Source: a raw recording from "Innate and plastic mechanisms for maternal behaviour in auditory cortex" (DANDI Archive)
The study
Mouse pups away from the nest emit ultrasonic distress calls, and virgin females can learn to retrieve them while co-housed with a mother and litter. The authors imaged excitatory or inhibitory neurons while playing tones, recorded pup calls and calls morphed to be faster or slower, to ask how much of the cortex's sensitivity to calls is innate and how experience and oxytocin shape it.

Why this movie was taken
It is one of many recordings made at successive stages of co-housing, and was not chosen for what it shows. Virgin female NV47 (C57BL/6) was imaged in vivo when she had just begun to retrieve pups. The single grey panel shows a calcium indicator (name not recorded) in inhibitory neurons; a cell brightens as calcium rises with firing. The session name lists calls j1a and j3a (non-prototypical) and j8a (prototypical, i.e. with the most common interval between syllables). Sound times are not stored, so brightening cannot be tied to a call. The clip covers 59.14 s in 232 frames, about 0.26 s apart, from raw frames 348-581 of 1220. It is a 3-frame (0.8 s) running mean, lightly smoothed, at fixed contrast, with no motion or bleaching correction. Scale and depth are not recorded; the picture may be rotated or mirrored.

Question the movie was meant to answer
Do inhibitory neurons change in brightness while prototypical and non-prototypical calls are played at this stage, and if so which cells and when?

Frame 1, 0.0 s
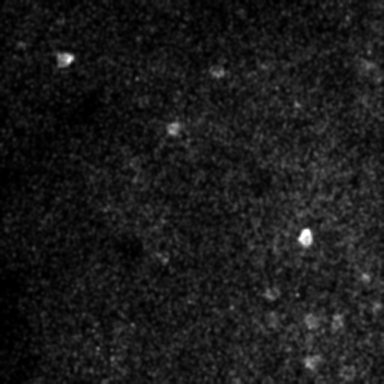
Inhibitory neurons of auditory cortex are scattered singly among a larger, unlabelled excitatory population, and they release GABA onto excitatory cells and onto each other. Sound-driven input from thalamus and neighbouring cortical cells makes them fire; calcium then enters through voltage-gated channels, and the indicator reports it with a rise over fractions of a second and a slower decay. In other cortical work, such inhibition sharpens the timing and selectivity of excitatory responses, so a change in it could help a virgin female come to recognise pup calls. Here the experiment asks which of these cells respond as NV47, newly retrieving, hears calls with common or unusual syllable intervals.

At this moment the population looks mostly quiet. Roughly a dozen somata stand out from a faint, grainy neuropil, as expected for a sparse class. One compact soma is far brighter than the rest, a second isolated one is moderately bright, and a loose cluster beyond the brightest cell is dim, some members looking patchy or ring-like, probably because the indicator is largely kept out of the nucleus. A single frame cannot separate firing from resting level: the brightest cell may be active, heavily loaded with indicator, or chronically high in calcium. Only its later rise or fall can tell.

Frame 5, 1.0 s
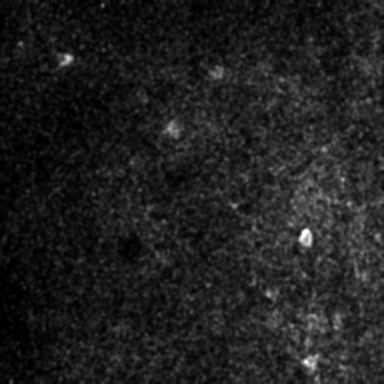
The neuropil around and beyond the brightest soma brightens diffusely over this second, building from about 0.5 s. It probably reports calcium entering the fine dendrites and axons of many inhibitory neurons as shared input arrives; in visual cortex such signals sum many axons and dendrites and rise coherently across the cortical surface (PMC5519560). A focal shift could brighten tissue too, but the somata barely move as the neuropil rises.

One soma at the far side of the cluster joins in: its signal above the local background about doubles between 0.5 and 1.0 s, so it has probably fired. Not every cell follows. The brightest soma loses about a quarter of its signal over the second and its centre dims, while the isolated soma far from the cluster falls by about 30% and loses part of its profile. Both look more like cells clearing calcium from activity before the clip began, although a small change of focal plane could help to reshape the far one. The brightest neuron's opening level was therefore not purely a resting one.

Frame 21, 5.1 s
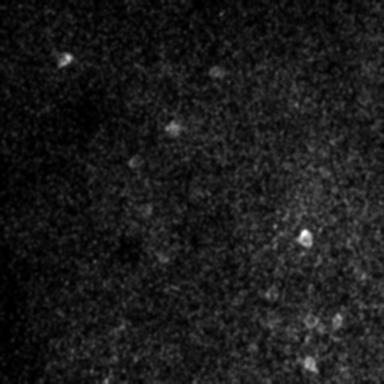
The inhibitory network shows a second episode of diffuse neuropil brightening, and one small soma shows a calcium transient with it. The first wave falls back by about 1.8 s without quite reaching its starting level; a larger one peaks around the brightest neuron and the cluster at 3.6-4.1 s and is nearly over by 5.1 s. Shared input raising calcium in many fine processes is the likelier cause. The cluster's ring-shaped somata do blur as the neuropil rises, but overlying signal from brighter processes would mask their dim rims, so blurring alone does not show that the brain moved through the focal plane. A small shift, perhaps when the animal moves, is not excluded.

The small soma between the two isolated mid-brightness cells and the dark, vessel-like gap climbs from 3.1 s to about three times its starting signal at 4.6 s, and half that gain or more is gone by 5.1 s. This brief rise and fall suits a short burst. The far-side cluster soma stays raised. The brightest neuron does the opposite: it keeps losing calcium until about 4.1 s, then begins to recover.

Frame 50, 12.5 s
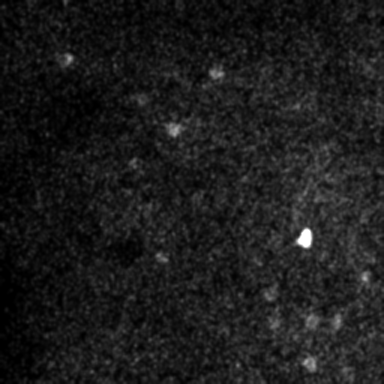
The brightest inhibitory neuron takes in calcium twice, first modestly and then strongly. The first rise starts at about 5.1 s, peaks at 6.1-6.7 s and is over by 8 s; two faint somata, one between the two isolated neurons and one beyond the central isolated neuron, rise with it. After a low near 9.7 s, the bright cell roughly doubles its signal by 11.3 s, reaches the display ceiling across most of its soma and is still there at 12.5 s. Its position and outline barely change, and the cluster soma nearest to it does not brighten, so a focal shift is an unlikely main cause. Probably a burst, or continued firing, lets calcium in faster than the cell can clear it. The saturated display hides the peak and whether the nucleus really filled.

The same two faint somata rise again: the one beyond the central neuron climbs from about 10 s to a peak at 12.3 s, and the other rises more weakly near 11.5 s. Such repeated partnership suggests shared input, but whether a call drove it is unknown.

The far-side cluster soma has meanwhile drained to its lowest level near 10 s.

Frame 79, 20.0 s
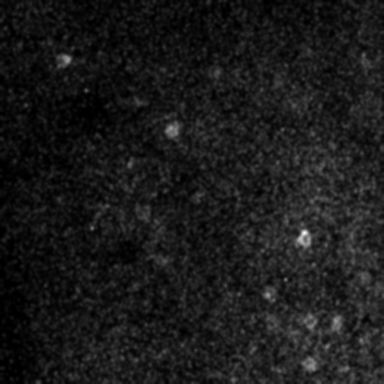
The brightest inhibitory neuron is now clearing the calcium it took in around 11-12 s, and its return toward baseline strengthens the reading of a real activity transient. It leaves the display ceiling by 13.8 s, rebounds slightly at 14.8-15.4 s, and from 17.4 to 20.0 s is a ring that only flickers. Its filled look at the peak therefore need not mean calcium entered the nucleus; saturated cytoplasmic signal could have hidden it. Pumps and exchangers remove calcium in the soma, and the indicator adds its own slow unbinding. The rebound suggests that renewed firing prolongs the fall.

That rebound belongs to a small shared episode at 14.6-15.1 s. The faint soma between the two isolated neurons reaches its highest level yet, one cluster soma and the far-side cluster soma brighten, and the neuropil rises briefly. The simultaneous rise in scattered cells suits a common input rather than spread from cell to cell. All then decline, as do the faint soma beyond the central neuron and the small one beside the vessel-like gap, by about 16.5 s. The shared fall is most simply calcium clearance, though small focal changes could add to it.

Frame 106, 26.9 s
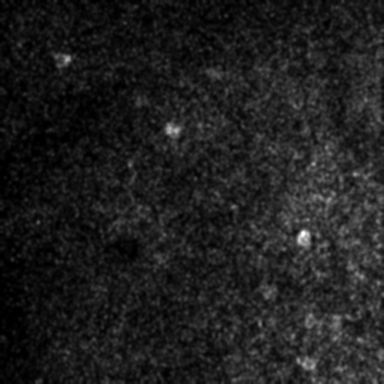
The brightest inhibitory neuron takes in calcium again, with about half the gain of its 11-12 s rise, and its two distant partners rise with it at different times. The bright neuron is still a ring at 22.3 s, climbs between 23.0 and 23.6 s, holds a plateau through 26.1 s and is back near its earlier level by 26.9 s. A short tail at 23.6 s may be a proximal dendrite. This rise follows the last large one by about 12 s, but the smaller one near 6 s breaks any simple period.

The faint soma between the two isolated neurons peaks briefly with the onset, at 23.6 s, and fades by about 24.5 s. The one beyond the central isolated neuron emerges from 22.9 s, is clearly round at 24.1-25.6 s and drops with the bright neuron by 26.6 s. The isolated neurons themselves do not rise comparably. Shared input could recruit the three cells, with differences in how they fire or clear calcium setting their time courses.

By 26.9 s the neuropil brightens diffusely again. The partners' fall begins before it, so it cannot be put down simply to that change or to any focal shift accompanying it.

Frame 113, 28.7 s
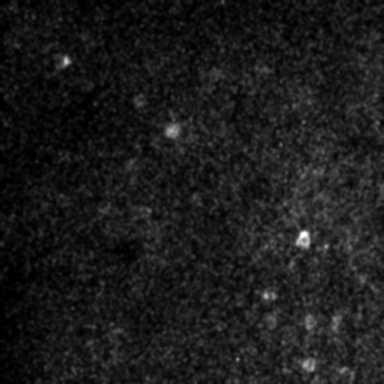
The inhibitory network passes through another episode of diffuse neuropil brightening, and the central isolated neuron shows a brief calcium rise as it wanes. The neuropil stays raised to about 28.2 s and is near baseline by 28.7 s, consistent with many fine processes admitting and then clearing calcium under shared input. The cluster somata sharpen as it dims, which the loss of overlying signal can explain without a change of plane.

The central neuron gains about half its signal between 26.9 and 27.9 s, stays rounded and bright at 28.2 s, and is back down by 28.7 s. The far-side cluster soma rises more weakly at the same time, and the nearest cluster soma follows. A short burst is likely in the central cell. The tissue does shift sideways at about 28 s, by well under a tenth of a soma's width, and the far isolated neuron shrinks to a compact spot, so a small focal contribution remains possible.

The brightest neuron takes little part. It stays low to 28.2 s and only edges up at 28.7 s, so a raised neuropil does not by itself lift its somatic signal.

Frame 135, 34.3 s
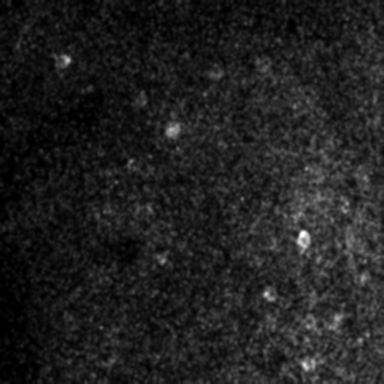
The brightest inhibitory neuron loads calcium slowly and modestly, then falls to a low. It climbs from 28.7 s to a peak at 31.2 s, when its signal is about a third above its starting level, and drops through 32.3 s to its lowest point of this interval at 33.8 s. Its shape changes are less informative: the centre looks fuller at 30.5 s, and the ring is lost at 33.3 s without any overall rise. The gradual gain suits scattered spikes rather than one burst. The faint soma beyond the central isolated neuron also rises weakly near 31.7 s.

The central isolated neuron stays low after its brief 28 s rise, then gains about a third between 33.0 and 34.1 s. The tissue shifts slightly at this time, so firing is not certain. The small soma beside the vessel-like gap shows at 29.7-30.2 s, fades, and begins to return at 34.3 s.

At 34.3 s the neuropil near the brightest neuron is rising steeply again, with that small soma and the brightest neuron both turning upward. This suits the start of shared input better than a focal change alone.

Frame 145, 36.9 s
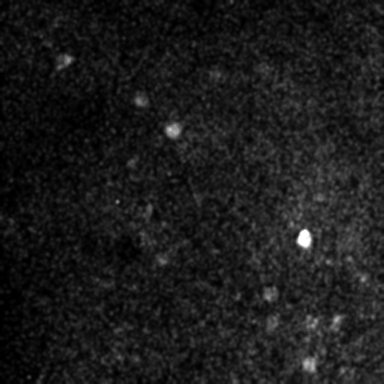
Several inhibitory neurons load calcium together, led by the brightest one. It is still a ring at 34.3 s, brightens by 34.8 s and fills by 35.1-35.3 s; it dips slightly at 35.8-36.4 s and fills again by 36.9 s, so firing probably continues, though the display ceiling hides its course. The small soma beside the vessel-like gap peaks as early as 34.8 s. The faint soma between the two isolated neurons triples its signal by 35.6 s, and the far-side cluster soma peaks last, at about 36.1 s. The neuropil is high from 34.3 to 36.1 s and falls back by 36.9 s. Scattered cells and fine processes rising within two seconds make common input likely, with each cell answering at its own time.

Recruitment is selective. The faint soma beyond the central isolated neuron, which rose with the bright cell near 24 s, hardly responds now, and the nearest cluster soma keeps its level, so one trigger does not engage the same set each time. The central isolated neuron stays moderately raised.

The bright cell's three largest rises begin about 12 s apart, but its smaller ones near 6 and 31 s fall outside that spacing, so a periodic drive is not established.

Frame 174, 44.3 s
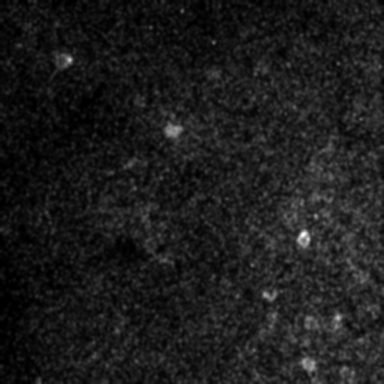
The brightest inhibitory neuron finishes its longest visible calcium rise. It stays at the display ceiling through 39.4 s, dims by 40.5 s, and its dark centre returns by 41.7 s and is clear at 44.3 s. About five seconds of near-continuous saturation suggests continued firing or a larger calcium load that took longer to clear; saturation hides which.

Its distant partners let go sooner. The faint soma between the two isolated neurons holds a lower second plateau to 38.9 s and is back near baseline by 39.7 s. The one beyond the central neuron joins late, peaks at 38.4 s and fades by 40.5 s. The cells may share a trigger but differ in when and how long they fire. The central isolated neuron stays fairly full to about 41 s, then dims.

The cluster soma nearest the brightest neuron now responds in its own right. Its ring brightens by about half between 37.6 and 39.2 s, stays raised to 42.8 s and declines by 44.3 s, when it has lost part of its outline. Because it peaks as the bright cell begins to clear, it has probably fired later or for a different reason. A slow change of focus could add to this, but other cluster rings do not brighten with it.

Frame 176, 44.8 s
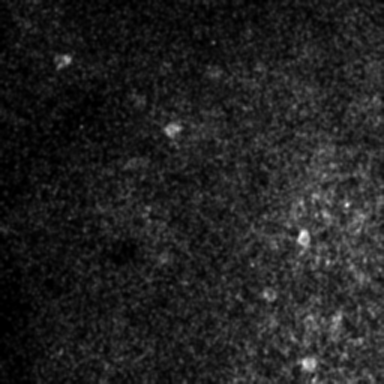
The neuropil around and beyond the brightest inhibitory neuron brightens by about a third between 44.3 and 44.8 s and turns coarsely speckled, and the far-side cluster soma starts to load calcium with it. That soma gains nearly half its signal in the same half second. Many fine dendrites and axons are probably admitting calcium together under shared input; the speckles suit varicosities or dendrite segments that are more active than their surroundings. Two cluster somata lose definition against this brighter background, while the nearest one closes its broken ring.

A small focal change may accompany it. The far isolated neuron's thin process, probably a dendrite, fades at 44.5 s and is gone by 44.8 s, and a neuron cannot retract a dendrite in half a second; the process either left the plane or lost its calcium signal. That soma itself stays in place with much the same brightness, so any movement is slight and does not explain the neuropil rise well.

The brightest neuron keeps its dark centre and gains only a faint tail. It stays near its lowest level, so it is not among the cells recruited here.

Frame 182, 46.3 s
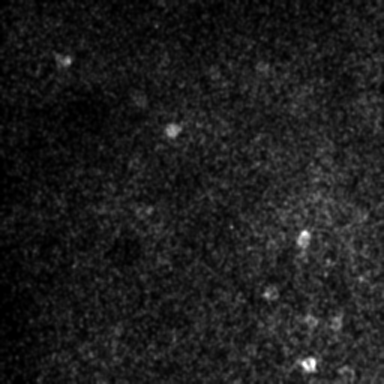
The soma at the far side of the cluster now shows a strong calcium rise, separate from the usual brightest neuron. It is moderately bright at 44.8 s, climbs through 45.3 s and peaks at about 45.8 s with roughly twice its 44.3 s signal, reaching the display ceiling in places; it has lost little by 46.3 s. The rise begins while the neuropil is climbing and holds as the neuropil fades, so a burst of spikes is likely. Its two lobes around a dark notch suit cytoplasm around an indicator-poor nucleus, although a slight change of plane could sharpen them.

The usual brightest neuron is out of step. Its overall signal reaches one of its lowest levels at 45.6 s, so the fuller look of its centre at 45.6-45.8 s is not calcium entry; a bright cap remains at one end at 46.3 s as it starts to recover. Input strong enough to drive the neuropil and the far-side cell therefore does not obligatorily drive this neuron, which may receive different inputs or be inhibited.

The neuropil passes its peak at 45.1 s and is nearly down by 46.3 s. Its brighter puncta hold their positions for about a second, as active processes would.

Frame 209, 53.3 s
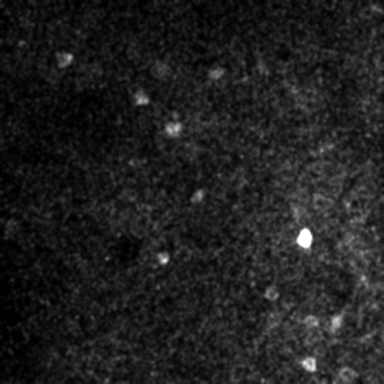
Several inhibitory neurons gain calcium together at the end of this interval. The brightest neuron is largely filled at 52.2 s and completely at the display ceiling by 53.3 s. The faint soma between the two isolated neurons is already up at 52.2 s and has more than doubled by 53.0 s. The small soma beside the vessel-like gap rises equally fast, another between the central and brightest neurons becomes distinct, and the faint one beyond the central neuron rises more weakly. Shared input would explain such scattered recruitment. The nearest cluster soma keeps its ring without a lasting rise, so not every cell responds and a general focal shift is unlikely.

The brightest neuron approaches this response through irregular activity. It rises to a brief peak at 47.6 s, weakens by 48.6 s, rises again at 49.2-49.7 s and dims by 50.9 s before the strong rise. Irregular bursts, or unevenly spaced sounds, fit better than a fixed period.

The far-side cluster soma stays high to about 48 s, drops to half its peak by 48.9 s and partly recovers, so its firing probably eased and then resumed. A small sideways shift near 48.6 s may deepen the dip.

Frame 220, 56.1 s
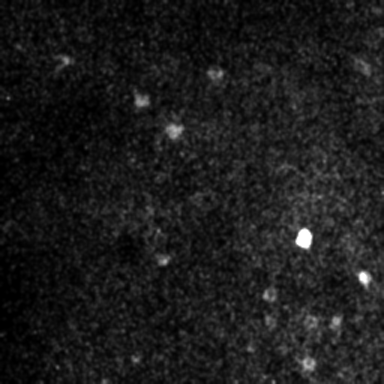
A previously near-silent inhibitory neuron now joins the response with a strong calcium rise, and recruitment reaches its widest. Beyond the brightest neuron, this cell is only a punctum at 53.3 s, grows through 53.8-54.3 s, nears the display ceiling by 54.8 s and stays high to 56.1 s, about four times its starting signal. The nearest cluster soma keeps its modest ring meanwhile, so focus is an unlikely cause; probably a burst or continued firing is loading the cell. The brightest neuron stays at the ceiling throughout, and the faint soma between the two isolated neurons and the small one beside the vessel-like gap hold their gains to about 55.5 s.

Other cluster cells behave more briefly. One soma peaks at 53.8-54.3 s and fades by 56.1 s, while two ring-like cells rise threefold or nearly so within half a second, by 53.8 s, and weaken over about two seconds. That abrupt onset and gradual decline, as the neuropil peaks, suit a shared volley followed by calcium clearance. The small soma between the central and brightest neurons peaks then too. Shared input therefore seems to recruit cells that differ in onset and duration, but no call can be assigned.

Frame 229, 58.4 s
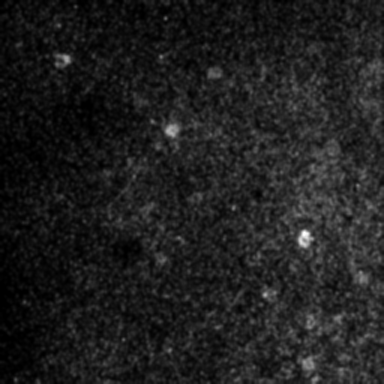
The inhibitory neurons recruited at 52-55 s are now clearing their calcium, so the shared response is ending. The late-joining neuron is still bright at 56.3 s, shrinks to a compact core by 56.8 s and is weak by 57.9 s. The brightest neuron is still largely at the ceiling at 56.8 s, then its dark centre reopens from 57.3 s and it is a ring again by 57.9 s, still well above the others. The small soma beside the vessel-like gap is at baseline by 57.3 s, and the faint one between the two isolated neurons falls to less than half by 57.6 s. All fall before the neuropil rises, while the nearest cluster soma keeps its ring, so firing has probably eased or stopped and extrusion now outpaces entry. The faint soma beyond the central neuron lingers longest, fading only slightly by 57.9 s, so clearance or residual firing differs between cells.

At 58.4 s the neuropil brightens again and thin oblique processes appear. Shared input to fine processes is a likely reason, although the far isolated neuron becomes a clear ring, so a slight shift of plane may contribute. The late-joining cell's last step to a faint, broad ring may be partly focal.

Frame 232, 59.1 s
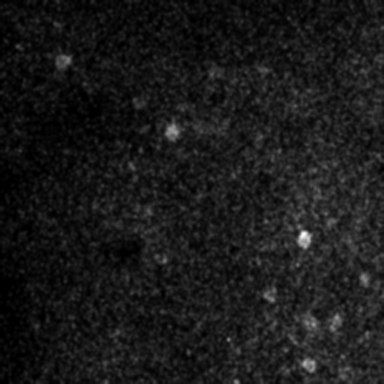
The inhibitory population ends the clip without a clear new somatic response. Neuropil brightness falls steadily from 58.4 to 59.1 s, back to its quiet level, as fine processes probably clear calcium after waning shared input; several cluster somata become clearer as this overlying signal drops. The thin oblique processes also vanish, and a faint, broad ring-shaped soma in the neuropil near the brightest neuron dissolves. A loss of structure this quick could be calcium leaving dim processes or a slight shift of focus, and the frames do not separate them. The faint soma beyond the central isolated neuron, last of the recruited cells to fade, nears its baseline too.

The brightest neuron keeps its ring through 58.9 s. Its centre looks fuller at 59.1 s, but its overall signal does not rise, so this is not evidence of renewed calcium entry.

Across the clip, that neuron provides the strongest evidence of repeated firing, with others joining intermittently and most of them together at 52-56 s. Without sound times, the movie cannot show whether prototypical or non-prototypical calls drove them.

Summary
Sparse inhibitory neurons in auditory cortex fire when excitatory input outweighs inhibition. Calcium then enters their somata, and pumps and exchangers clear it over seconds. Their GABA would restrain excitatory cells and one another, though this movie shows only calcium.

One neuron with a high baseline dominates. It is clearing calcium when the clip opens, rises modestly at about 6 s, strongly at 11-13 s, by about half as much at 23.6-26 s, slowly to 31 s, and strongly at 35-39.5 s. Brief rises at 47.6 and 49.7 s precede its largest, at 52-57 s, so no fixed period holds. Two distant faint somata often rise with it: one between the two isolated neurons (about 6, 23.6 and 35.6 s) and one beyond the central neuron (about 6, 12 and 25 s). A far-side cluster soma fires on its own schedule, most strongly at 45-48 s, when the dominant cell is at its lowest. At 52-56 s recruitment is widest, taking in about ten somata, including a nearly silent neuron that joins at 54 s. Diffuse neuropil brightening recurs, largest near 1, 4, 27, 35, 45 and 54 s. Most somata keep their place and outline through it, so it probably reports shared activity in fine processes, with small focal shifts not excluded. By 59.1 s most cells are back near baseline.

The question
The movie answers this partly. Some inhibitory neurons do change in brightness. The brightest one is most convincing, since it fills at 11.3, 35-39.5 and 53-56.8 s with little change in outline and without its nearest neighbour brightening to match. The faint soma between the isolated neurons, the one beyond the central neuron, the far-side cluster soma (44.8-48 s) and the small soma beside the vessel-like gap (34.8 and 52.5-55.5 s) are also likely responders, as are the late-joining neuron and three cluster cells at 53.5-56 s.

Whether calls drove any of these rises, and whether prototypical and non-prototypical calls differ, is not answered at all. That needs sound times, repeated trials and motion-corrected, unsaturated traces. One clip also cannot show an effect of co-housing.

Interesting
1. The brightest neuron combines a high resting signal with rises lasting several seconds. It is also the dominant, repeatedly active cell in another recording at this stage and in one 24 h after first retrieval. It could be a tonically active subtype, or a cell overloaded with indicator, which buffers calcium and slows decay. The rises are fairly certain; their cause is not. Unsaturated traces, subtype labelling and cell-attached recording would separate these.

2. Distant neurons follow the brightest one while its nearest neighbour and the far isolated cell do not. The faint soma between the isolated neurons tracks it closely (correlation 0.78 here, 0.62 without the last episode, and 0.74 and 0.85 in the other two recordings of this mouse); the one beyond the central neuron does so more loosely. They probably share input, sound or behavioural state. Locomotion raises activity in three inhibitory classes in visual cortex during visual stimulation (PMC5030095). The coupling is moderately certain, its source is not; silent-period and running recordings would test it.

3. Neuropil episodes are not tied to sideways tissue displacement and do not lift the brightest neuron consistently: at 45 s the neuropil peaks as that cell is near its lowest. Adding brighter neuropil to quiet frames is enough to blur dim somata. The neuropil of striatal cholinergic interneurons represents their collective spiking (PMC6338468), and something similar may happen here, with arousal as one possible driver. Movement through focus remains possible, since depth was not tracked. A calcium-independent reference fluorophore, with running and pupil recordings, would separate them.

